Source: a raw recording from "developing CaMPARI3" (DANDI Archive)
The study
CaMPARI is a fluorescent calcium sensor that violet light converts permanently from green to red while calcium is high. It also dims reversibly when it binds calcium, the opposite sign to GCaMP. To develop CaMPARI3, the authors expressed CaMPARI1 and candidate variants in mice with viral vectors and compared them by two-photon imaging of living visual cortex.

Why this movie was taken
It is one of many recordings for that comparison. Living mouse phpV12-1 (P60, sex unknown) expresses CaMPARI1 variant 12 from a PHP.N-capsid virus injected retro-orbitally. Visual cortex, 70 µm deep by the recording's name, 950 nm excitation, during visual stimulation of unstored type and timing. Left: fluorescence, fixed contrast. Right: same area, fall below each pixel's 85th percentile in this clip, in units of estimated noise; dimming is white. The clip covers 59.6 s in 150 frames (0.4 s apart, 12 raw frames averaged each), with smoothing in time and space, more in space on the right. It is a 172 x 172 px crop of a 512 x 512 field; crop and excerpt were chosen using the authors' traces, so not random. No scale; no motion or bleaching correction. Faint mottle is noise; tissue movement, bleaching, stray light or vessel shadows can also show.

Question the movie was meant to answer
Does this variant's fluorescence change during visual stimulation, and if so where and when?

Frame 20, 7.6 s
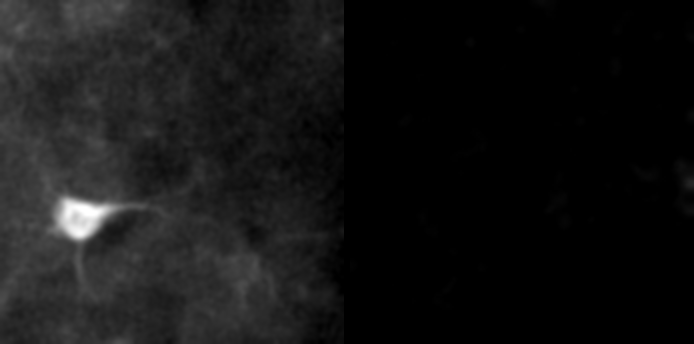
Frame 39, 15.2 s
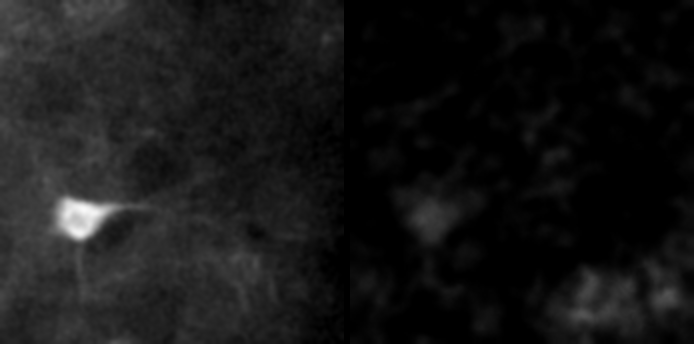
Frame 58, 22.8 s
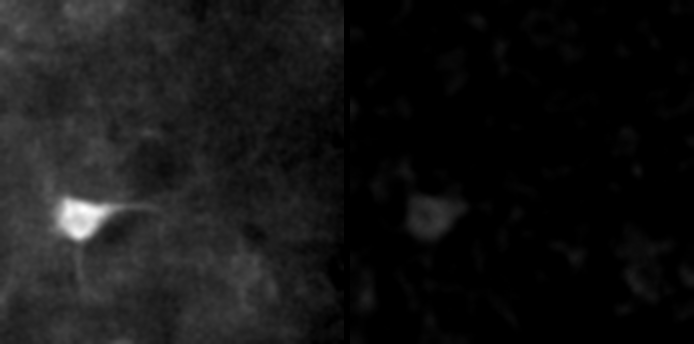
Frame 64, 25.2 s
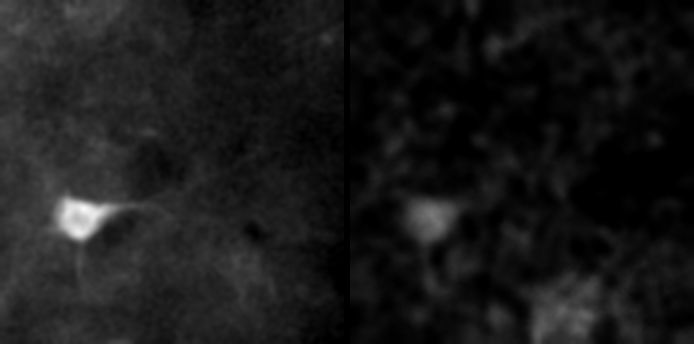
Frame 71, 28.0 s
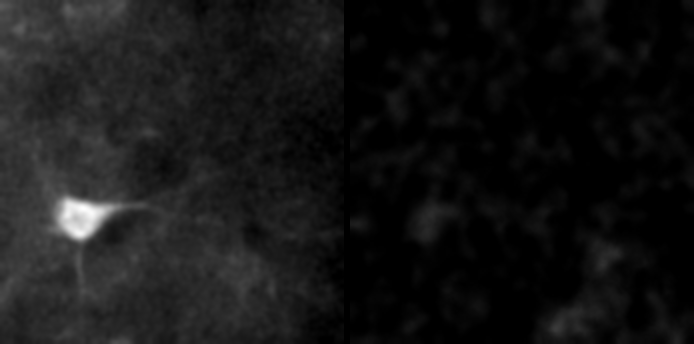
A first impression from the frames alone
Somatic dimming depth rises and falls smoothly over successive cycles of about 8 s, like a tuning curve read out in time. Seen: dips begin near 14, 22, 30, 37, 45 and 53 s, with measured depths in the notes of about 5, 9, 10, 7, 5 and 5%. The notes set aside a very faint somatic patch at 6.0 to 6.8 s, which fits the same grid as a possible seventh, weakest cycle. The depths climb to one peak and decline instead of scattering. Inference: if a stimulus feature such as grating direction stepped in order every 8 s or so, a broadly tuned neuron would draw its tuning curve this way, and this variant's negative-going signal would be graded enough to show it. Rivals: slow drift of the focal plane or of arousal could modulate equal responses, movement contributes to some dips, and the last dip is mostly shared with the surroundings. Stimulus order and timing are not stored.

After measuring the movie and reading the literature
One neuron dims roughly every eight seconds, unevenly
A mouse visual-cortex neuron with a calcium sensor that darkens during activity dimmed about every 8 seconds, probably in step with moving stripes, but only one of seven dims clearly stood out from surrounding tissue under every correction, so one minute of film cannot be called a tuning curve.

What a tuning curve needs is missing or unfavourable. The order of directions and the stimulus times are not stored, the clip is shorter than one eight-direction set (64 s), and shuffling the seven depths shows they are no smoother than chance (p=0.15). The surrounding tissue follows the same envelope (r=0.87).

What is seen: one neuron, n=1, dims repeatedly. On an 8-s grid from 5.7 s its soma falls 1.4, 5.0, 8.6, 9.7, 4.6, 2.4 and 3.6%, and two proximal processes follow. Saturated pixels and in-plane motion (under 0.25 raw pixel, R2 0.14) do not produce this. After division by surround, 2 of 7 trials, at 22 and 30 s, exceed all 242 control patches. If a detector offset of 300-400 units is assumed, only the 30 s trial clearly remains. The 6 s patch and the late dips do not stand out. There are off-grid dips too.

The clock is probably, but not provably, the stimulus. The file's 9640 frames at 30 Hz last 321.3 s. An earlier protocol in this line of sensor work is 4 s blank, 4 s grating, eight directions, five repeats, 320 s (PMC4846379), and a CaMPARI comparison used 950 nm with 4 s gratings and 4 or 8 s grey (PMC9871923). Blank-first trials from file start predict the dip times, although I chose that phase after seeing them. Across five other movies, largest-dip phases do not cluster (p=0.64); best-response phases do, 2.6-4.8 s in 5 of 5 (p=0.021), a later test, so suggestive. The rhythm in this cell alone is not significant (p about 0.2).

The shared dimming may be untuned neuropil calcium, out-of-focus light or haemodynamic occlusion; gratings lower even calcium-insensitive GFP fluorescence in V1 (PMC12119086). A focal shift is not excluded: soma width changes by about 1% at most, but the nucleus/soma ratio falls on several trials.

Processing: crop and excerpt were chosen for the clearest dip, so a peak inside the clip is expected by selection. Time smoothing (0.4 s) and 12-frame averaging cannot create 8-s dips. The right panel's per-pixel baseline and noise scaling exaggerate bright cells, so I used the left panel.

Unequal CaMPARI dimming to grating directions is already published (PMC9871923). No other movie (0 of 5) shows the same curve, though 811 has a short graded run. No CaMPARI3 paper was found. The deciding test is to fold the full 321 s at 64 s.

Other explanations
1) Trial variability or slow arousal/anaesthesia modulation of near-equal responses: FOR, surround envelope r=0.87, smoothness p=0.15, a single pass. AGAINST, the 30 s soma excess is not matched by surround. About 45% as the source of the envelope; not separable from tuning here.
2) Haemodynamic occlusion: PMC12119086 reports that gratings lower activity-independent GFP fluorescence in L2/3 of V1. FOR, field-wide dips of 1-4%. With an offset near 400 the ring falls 5-8% on trials 2-4, close to the soma's 6-12%, so much of the dip could be shared. AGAINST, the 30 s excess near 7% at offsets 0-450. About 60% as a contributor, 15% as main cause. Untuned neuropil calcium or out-of-focus light from this cell could equally give the shared part.
3) Focal shift: AGAINST, soma width changes little and edge ratio does not follow the signal (r=0.04). FOR, nucleus/soma ratio falls on five of seven trials (r=0.32), width rises 1.2% at 30 s, and no second bright cell or unlabelled bright landmark in the crop serves as a z control; the other tissue also dims. About 20%; not excluded.
4) Spontaneous events with chance spacing: AR(2) p about 0.2. About 15%.
5) Display saturation: excluded, the unclipped-pixel trace is the same. Detector offset: changes how many trials stand out (2 to 1 of 7), not the 30 s trial.
Probabilities overlap because several may contribute.

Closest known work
Nearest: PMC9871923 (opened). Same: CaMPARI1 in V1, 950 nm, drifting gratings in eight directions; reports fluorescence decreases during stimulation and classifies 'tuned' and 'oriented' cells; the Figure 4A caption says it shows example traces of such cells (figure not seen). Differs: local AAV injection, CaMPARI1/2 rather than variant 12, trial statistics over 40 trials. Left as new: only that one variant-12 neuron shows unequal dips in one minute; no new kind of result.
PMC6202339 (opened): CaMPARI2 green signal at 950 nm to eight directions; Fig 4b caption describes example cells including a broadly tuned one (OSI 0.22). Differs: 8 s blank, CaMPARI2.
PMC4846379 (opened): the 4 s blank + 4 s grating, 40-trial, 320 s protocol, red positive-going sensors; order of directions not found in passages read.
PMC10570384 (opened): 4 s grating and 4 s grey with jGCaMP7s.
PMC12119086 (opened): grating-evoked fluorescence loss in calcium-insensitive GFP.
PMC6181368 (opened): eight-direction responses; no order found in passages read.

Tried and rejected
Checks failed for software reasons and were redone. Folding whole-crop means of all six movies at a common absolute period gave a broad best near 8.1 s, coherence 0.17 against mean single-movie amplitude 0.27, with no significance test. Largest-dip phase test not significant. Regression on surround, far tissue and motion removed the envelope; it over-corrects if surround carries the same drive, but counts against a robust curve. In my first submission I called surround landmarks 'envelope-free' and treated detector offset as excluded; both were too strong. The surround shares part of the envelope, and offset-matched controls cut the clear trials from two to one. In this movie phase 4 ranks 5 of 40 (soma) and 7 of 40 (soma/ring), with the best at 3.6 s; gratings starting at multiples of 8 s (phase 0) do not fit.

